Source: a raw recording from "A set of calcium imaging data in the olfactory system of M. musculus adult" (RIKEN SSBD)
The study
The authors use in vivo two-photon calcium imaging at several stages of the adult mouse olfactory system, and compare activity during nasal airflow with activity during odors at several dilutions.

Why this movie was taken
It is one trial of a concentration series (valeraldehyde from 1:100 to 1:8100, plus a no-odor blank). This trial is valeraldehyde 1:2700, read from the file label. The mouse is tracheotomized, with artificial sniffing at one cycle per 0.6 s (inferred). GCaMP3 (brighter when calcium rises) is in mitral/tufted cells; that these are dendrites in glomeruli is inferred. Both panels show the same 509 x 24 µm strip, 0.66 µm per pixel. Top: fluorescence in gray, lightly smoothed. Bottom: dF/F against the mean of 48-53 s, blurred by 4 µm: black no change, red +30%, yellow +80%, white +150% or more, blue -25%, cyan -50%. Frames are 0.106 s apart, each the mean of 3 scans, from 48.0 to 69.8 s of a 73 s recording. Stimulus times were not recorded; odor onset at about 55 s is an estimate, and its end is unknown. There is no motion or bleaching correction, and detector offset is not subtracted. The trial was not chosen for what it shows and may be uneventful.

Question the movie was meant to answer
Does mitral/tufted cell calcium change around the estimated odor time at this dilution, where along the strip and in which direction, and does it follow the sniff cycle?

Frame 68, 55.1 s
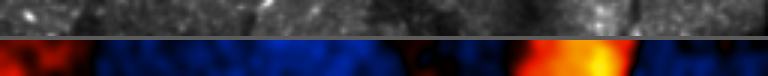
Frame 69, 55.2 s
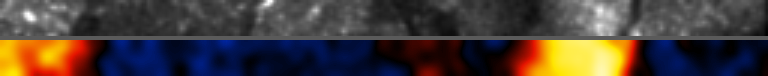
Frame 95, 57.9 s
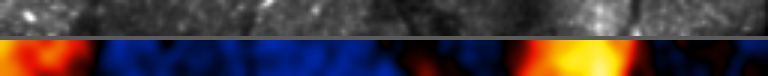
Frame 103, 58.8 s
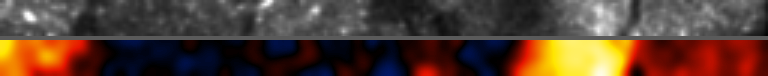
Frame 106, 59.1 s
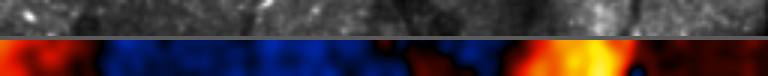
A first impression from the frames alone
A third, weakly labelled patch next to the strongest responder appears suppressed during odor. Seen: this patch is slightly below baseline on sampled frames from 55.2 to 61.0 s, ending abruptly where the first responder begins; before odor it was mixed around zero. The notes describe its later airflow pulses but not this decrease. Scattered or out-of-focus light from the bright responder should raise signal here, so a decrease is hard to explain as spillover. Inference: it is another airflow-driven glomerulus silenced while odor drives others. With the left neighbour, that makes suppression widespread among airflow-driven patches, both next to a responder and further away. The low resting fluorescence makes its dF/F size uncertain.

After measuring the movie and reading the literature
Odor quiets a sniff-paced patch beside strongest responder
While one patch of a mouse's olfactory bulb lights up strongly to an odor, a dim patch next to it loses most of its pulsing with each artificial sniff and dims slightly; the loss of pulsing recurs at other doses, but about half of the dimming also occurs without odor.

Beside the strongest valeraldehyde responder lies a dim patch of mitral/tufted fluorescence, about 28 µm along the strip, that pulses with the 0.6 s artificial sniff. The main caution comes first: with no odor its mean also falls, by 3.6%, and the confidence interval (-6.4 to -1.5%) overlaps that of this trial (-9.4 to -5.9%). The mean drop alone is therefore not shown to be odor-specific.

The reader's observation is nevertheless there: the dF/F panel is net blue in 56 of 56 frames, and the gray panel falls 7.7%. The pulses are more telling. Peak-to-trough size per sniff drops from 6.3 to 2.2, in 8 of 8 odor cycles, and recovers. Troughs hardly fall (35.7 to 34.8), so what is lost is mostly the sniff-locked peak. Across the dose series pulse size falls in 4 of 4 odor trials, most at 1:900 (7.2 to 1.5). In the blank it falls less, from 5.0 to 3.7 (p 0.07). At 1:100 a brief rise comes first, and the mean change is not significant.

Light from the responder adds signal and so cannot cause the dimming, and subtracting 1-8% of the responder leaves the pulse loss in place. The patch shifts at most half a pixel in the main movie, and dark stripes do not dim. Focus shift cannot be measured. Three-scan averaging keeps about 5.6 frames per sniff and shows the pulses before and after.

The interpretation holds in part. A sniff-paced patch is suppressed while odor drives others; that it is one glomerulus, that its pulses come from airflow and not trace odor, and that the cause is inhibition in the bulb are all untested. 'Widespread' silencing is not supported: at 1:2700 the two larger sniff-paced regions drop 5-12% in mean but keep most of their pulse. At 1:900 they become excited while the patch stays suppressed. Because the pulse loss is selective, reduced receptor input (about 30%) is nearly as likely as inhibition in the bulb (about 40%).  Valve or flow changes probably add to the mean drop; the blank is not inert, with three regions rising 18-40%.

Suppressed mitral/tufted glomeruli among excited ones, and switches from suppression to excitation with dose, are reported in PMC11908152. What is left as new is one example of selective loss of sniff-paced pulses, from one mouse, one field and one trial per dose. The likely source paper could not be opened.

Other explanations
(1) Reduced sensory input: inverse agonism/antagonism at P3's receptor, or masking of its airflow response in sensory axons; about 30%. For: pulse loss is far stronger in P3 than in the bright regions. Against: weakly, the means of several regions fall together at 1:8100 and 1:2700. Needs axon imaging; not possible here. (2) Valve switching changes flow or background air: about 20% as main cause, about 50% as a contributor to the mean. For: blank falls 3.6% in P3 and 9% at x 375-400; blank pulses shrink 5.0 to 3.7. Against: odor trials lose much more pulse, and the bright regions keep theirs, so the sniff itself continues. Needs flow traces; none supplied. (3) Lateral or focus shift: about 3%. Against: P3 region shifts at most about 0.5 px in the main movie, sensitivity under 1% per px, dark stripes rise. Shifts up to 1-1.5 px occur in the 1:900 and 1:100 movies elsewhere in the strip; z not measurable. (4) Bleaching: under 1%, signal recovers above baseline. (5) Haemodynamic absorption: about 2%; untested directly, but it would not erase a 1.7 Hz pulse within a sniff.

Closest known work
PMC11908152 (opened), nearest: mitral/tufted glomeruli in awake mice over concentrations; 14% of categorised glomeruli increasingly suppressed (D), 10% suppressed then excited (DI); suppression scales with excitation in the same field; no clustering by type evident. Same: suppressed regions among excited ones; x 105-365 switch like DI. Differs: in the passages read, no loss of sniff-paced pulses. PMC13116878 (opened): attributes to the inferred source paper airflow responses in about 50% of glomeruli in axons and 80% in mitral dendrites; no odor suppression in passages read. PMC3027679 (opened): nasal airflow gives rat M/T cells respiration-locked firing; suppressive patterns are among its classes. PMC7335155 (opened): antagonism for odor mixtures in sensory neurons; bears on rival 1. PMC6367436 (opened): abstract reports lateral inhibition from a handful of unorganized surrounding glomeruli; cites Economo et al. 2016 on selective inhibition among glomeruli (PMC6474242, tried, not open). PMC3610170 (opened): general discussion only. Left as new: one example of selective pulse loss in one patch.

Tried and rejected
Rejected: spillover as cause of the drop or, by antiphase cancelling, of the pulse loss; lateral motion, bleaching, saturation, general dimming. Projection and averaging: each frame is the mean of 3 scans at 0.106 s, about 5.6 frames per sniff, so sniffs are not aliased and the excerpt includes before and after; the same averaging shows pulses before, after and in other regions, so it did not create the loss. Unsubtracted offset and scattered light make the true percentage uncertain. The bright white-to-red display did not create it: the gray panel agrees. Withdrawn from my first draft: that pulses are erased in several glomeruli (tiles show P3 is the clear case; the right-hand region falls 2.2 to 1.3 at x 640), and that the mean drop is clearly odor-specific. Correlation of P3 with the responder (0.71 before, 0.63 in odor) does not decrease and was not used; shared sniff timing and scatter confound it.

